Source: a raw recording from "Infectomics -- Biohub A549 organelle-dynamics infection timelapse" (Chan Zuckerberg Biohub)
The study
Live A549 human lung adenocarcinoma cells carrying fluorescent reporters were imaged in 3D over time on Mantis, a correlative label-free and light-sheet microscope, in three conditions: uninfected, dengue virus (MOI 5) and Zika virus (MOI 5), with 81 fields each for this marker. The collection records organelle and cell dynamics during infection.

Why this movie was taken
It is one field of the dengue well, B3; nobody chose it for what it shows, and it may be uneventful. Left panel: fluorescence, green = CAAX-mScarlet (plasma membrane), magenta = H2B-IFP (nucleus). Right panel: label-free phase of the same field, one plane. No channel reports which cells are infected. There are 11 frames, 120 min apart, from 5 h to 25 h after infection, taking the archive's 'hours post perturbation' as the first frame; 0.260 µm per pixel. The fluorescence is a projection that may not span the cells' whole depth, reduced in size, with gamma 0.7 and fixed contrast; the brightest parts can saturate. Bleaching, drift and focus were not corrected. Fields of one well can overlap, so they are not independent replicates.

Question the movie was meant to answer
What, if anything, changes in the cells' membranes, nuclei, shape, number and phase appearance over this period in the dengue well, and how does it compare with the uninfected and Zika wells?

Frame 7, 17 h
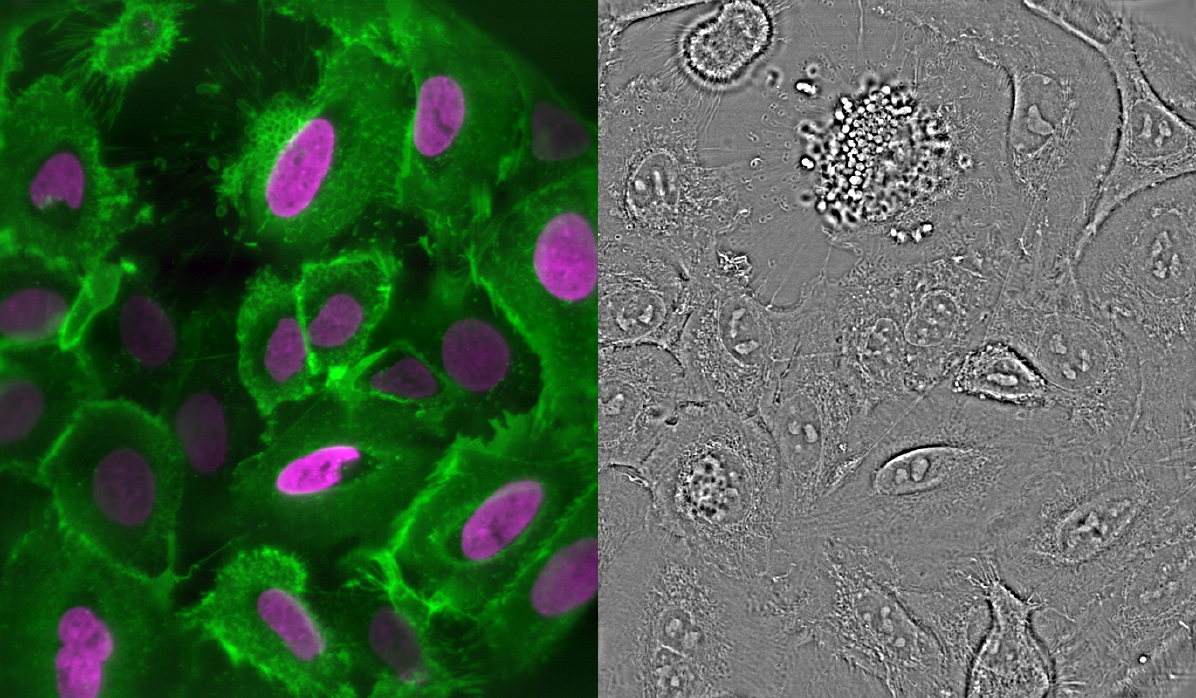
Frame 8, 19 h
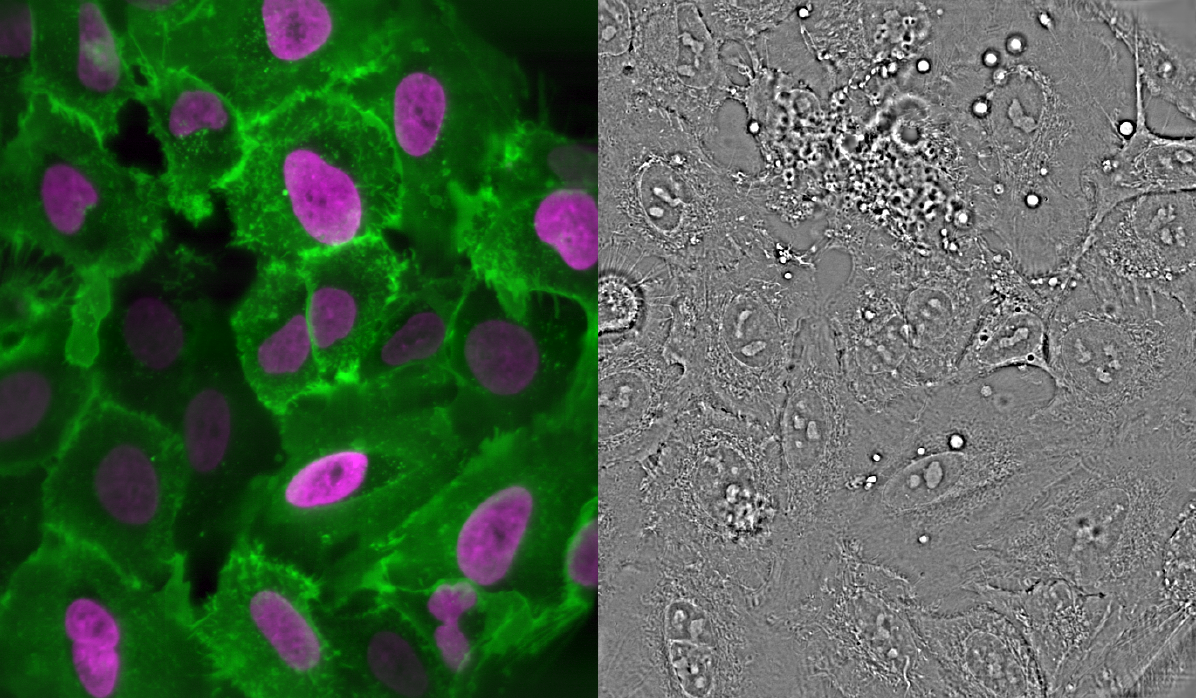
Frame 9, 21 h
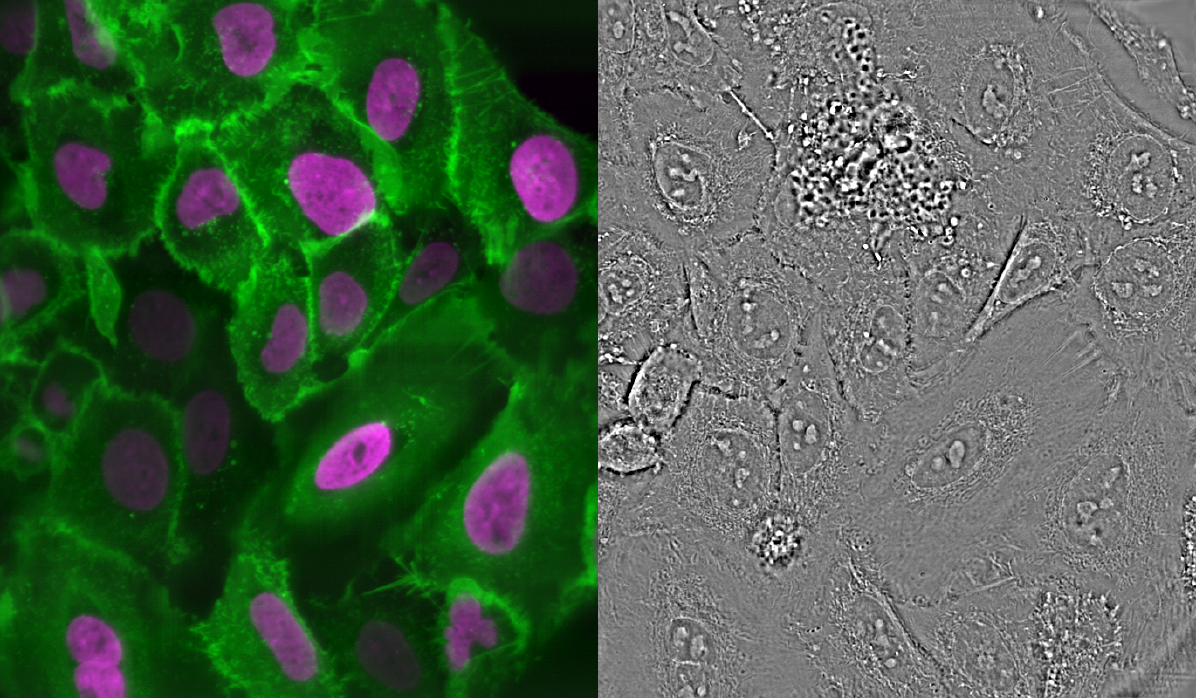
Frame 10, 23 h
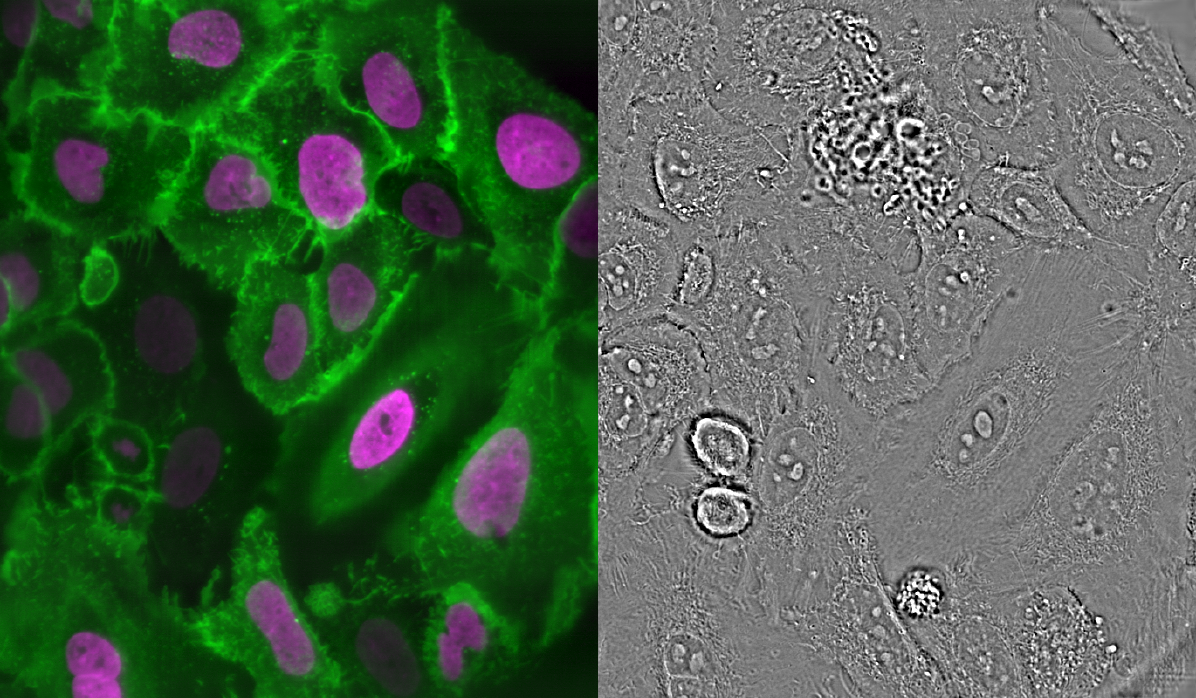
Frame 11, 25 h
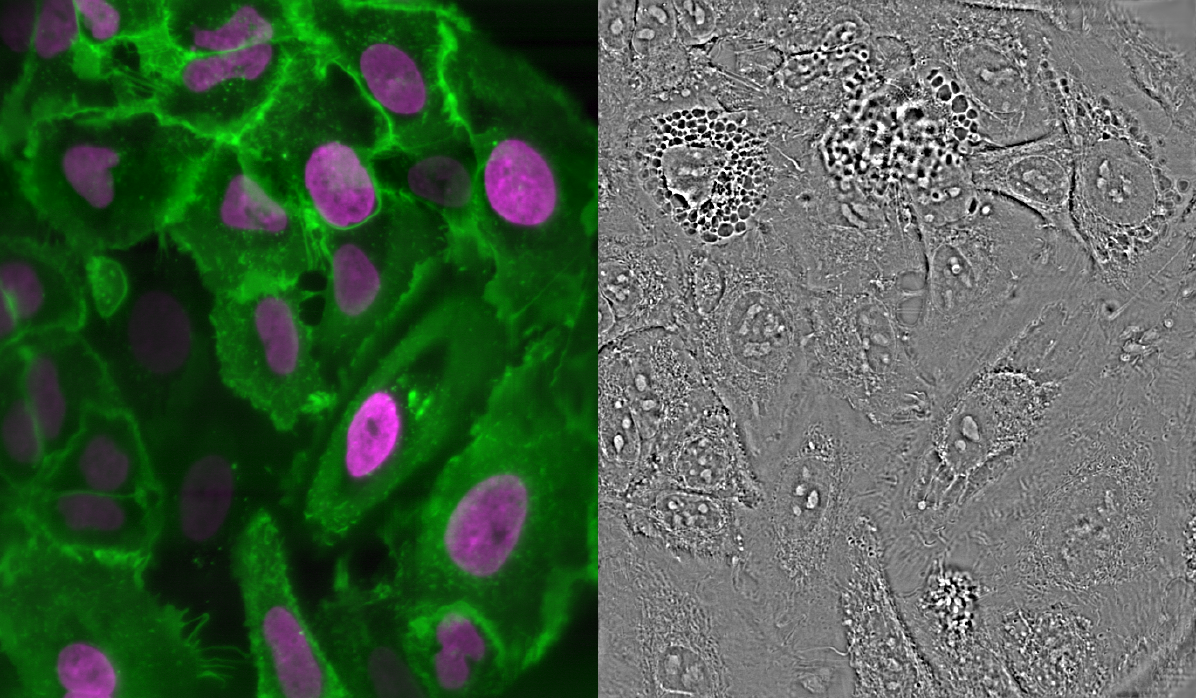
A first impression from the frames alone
Dispersed death debris regathers over a living neighbour and coarsens, followed by pale vacuoles in that neighbour. Frames: after the granular cell is lost at 17 h, its phase-dense debris spreads at 19 h, then forms a dense cluster over the neighbour at 21 h and becomes fewer, larger vesicles by 23 h. Pale vacuoles then appear inside the neighbour's border, and its nucleus is indented where membrane signal overlaps it. Passive debris would be expected to keep dispersing. Known: epithelial cells can clear apoptotic bodies by efferocytosis. Inference: the neighbour may be gathering and ingesting debris, with phagosomes fusing, and this could carry virus or overload lysosomes. Adhesion of debris to the moving dorsal surface is a simpler alternative.

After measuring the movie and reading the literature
Cell debris sits on neighbours, then vacuoles appear
Remains of one dead cell lie across its neighbours for eight hours without measurable coarsening, and the clear vacuoles that then appear in one of those neighbours also appear in two nearby cells that are not under the debris mass, so uptake of debris is neither shown nor excluded.

Two deciding tests could not be run: a z section to place the debris inside or above the cells, and a marker of infection. What follows is one death event in one movie.

Between 15 and 17 h a very large granular cell disappears. It was already granular, with a big vacuole, at 5 h. A pile of granules takes its place beside and over the neighbour's nucleus, and part of it is outlined by CAAX membrane, as blebs of a corpse would be. At 19 h the debris is wider, and it lies over 3 nuclei at 19, 21 and 23 h.

Regathering is weak. Width is constant from 19 h; the fall in area is 14-19% at low thresholds and absent at the highest, although the largest piece does become more connected. Coarsening is not measurable, while a 1.2-fold enlargement of the same image would be. Focus and projection could produce much of the apparent change: phase is a single plane, fluorescence is a projection that may miss part of the cells' depth, and blurred discs at 19 h suggest objects above focus. The projection could also make debris on a cell look as if it were in it, or hide phagosome rims. Frames 2 h apart can hide brief contacts.

The vacuoles are sharp and unlikely to be a projection effect, being seen in the single phase plane. At 25 h, 3 cells have them: the neighbour, a honeycomb cell to the left and a milder one to the right. That is 1 of 3 cells under the mass and 2 of the other 20. So an overlying mass is not necessary. Against my reading, all 3 are among the 11 nuclei nearest the mass and none are among the 12 further off (p about 0.09, cut-off chosen afterwards). Debris may also hide vacuoles in the 2 other covered cells. Small fragments or a local signal therefore remain possible.

The sequence repeats in 0 of 5 other movies, but few corpses there can be followed for long. The one Zika movie has late spaces around nuclei without debris on top, of a different shape; 2 uninfected movies show none in the frames viewed. With one well per condition this says nothing firm about virus.

The nearest paper opened shows that dying A549 cells leave vesicles that can be taken up; epithelial clearance of corpses and Zika vacuolation are also in print. What is left as new is a single unrepeated sequence without a mechanism.

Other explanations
Probabilities overlap because the rivals can be true together.
Uptake of a substantial part of the debris by 25 h: about 40%. For: 8 h on living cells, granules overlapping 3 nuclei, and loose balls disappearing; known in epithelia. Against: no measurable coarsening; weak phase/CAAX correlation (0.05-0.08, yet 2 to 3.5 times the shift-null spread of 0.02 at 19-25 h, so it is not evidence of absence).
Ingested debris, including small fragments, causes the vacuoles: about 20%. For: vacuoles at the edge of the mass and clustering of 3 cells near it. Against: 2 of 3 not under it; the honeycomb cell is the furthest developed.
Local signal or stress from the dead cell without uptake: about 20%. Same evidence.
Virus-induced vacuolation: about 30%. For: late spaces in the 1 Zika movie and none seen in 2 uninfected. Against: no infection marker, one well per condition, different vacuole shape, no honeycomb in the other 2 dengue movies.
Light, osmotic or medium stress: about 25%. Against: not seen in 2 uninfected movies; 3 of about 25 cells rather than a field-wide change.
Focus or height change explains the apparent coarsening: about 60%; grey defocused discs are present by 19 h.

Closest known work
Nearest: PMC12528690 (passages read). Dying cells, including influenza-infected A549, leave membrane footprints that round into about 2 µm vesicles; phagocytes take these up and they can carry virus to healthy cells. Same: A549, fibres and ringed vesicles where a cell retracted. Differs: influenza, substrate-bound tracks, macrophage uptake. Left as new: only one unrepeated sequence in a dengue well, debris on neighbours then vacuoles in 3 cells, with no mechanism.
PMC5158079 (passages read): epithelial cells engulf extruded apoptotic neighbours into lysosomal phagosomes. Differs: polarized monolayers with bacteria, and internalization was shown.
PMC7508361 (passages read): Zika gives paraptosis-like vacuolization in myoblasts; it cites Monel et al. 2017 (not opened) for massive vacuolization. Differs: Zika, muscle cells, infection shown.
PMC8121593 (abstract only): dengue exposure vacuolates monocytic phagocytes in whole blood. Differs: blood cells.

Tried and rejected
Blob detection for granule size: most blobs fell at the smallest allowed size. First debris mask took in ordinary cell texture and the honeycomb cell; replaced. Skewness as a focus test: 0.21 to 0.03, inconclusive. Phase/CAAX correlation for phagosome rims: ambiguous. Vacuole detector: also fires on debris (31 of 39 objects at 19 h lie in the debris mask), so its counts in other movies are not read as vacuoles. Nearest-nucleus assignment gives debris objects to cells without vacuoles, so cells were called vacuolated by eye; a check's printout is cut off at 25 h, so contact counts use 23 h. Premise that passive debris must disperse: one granular corpse at lower left stays compact from 5 to 25 h (210 and 158 µm²) while moving from (44,553) to (356,603), identity inferred from successive positions.

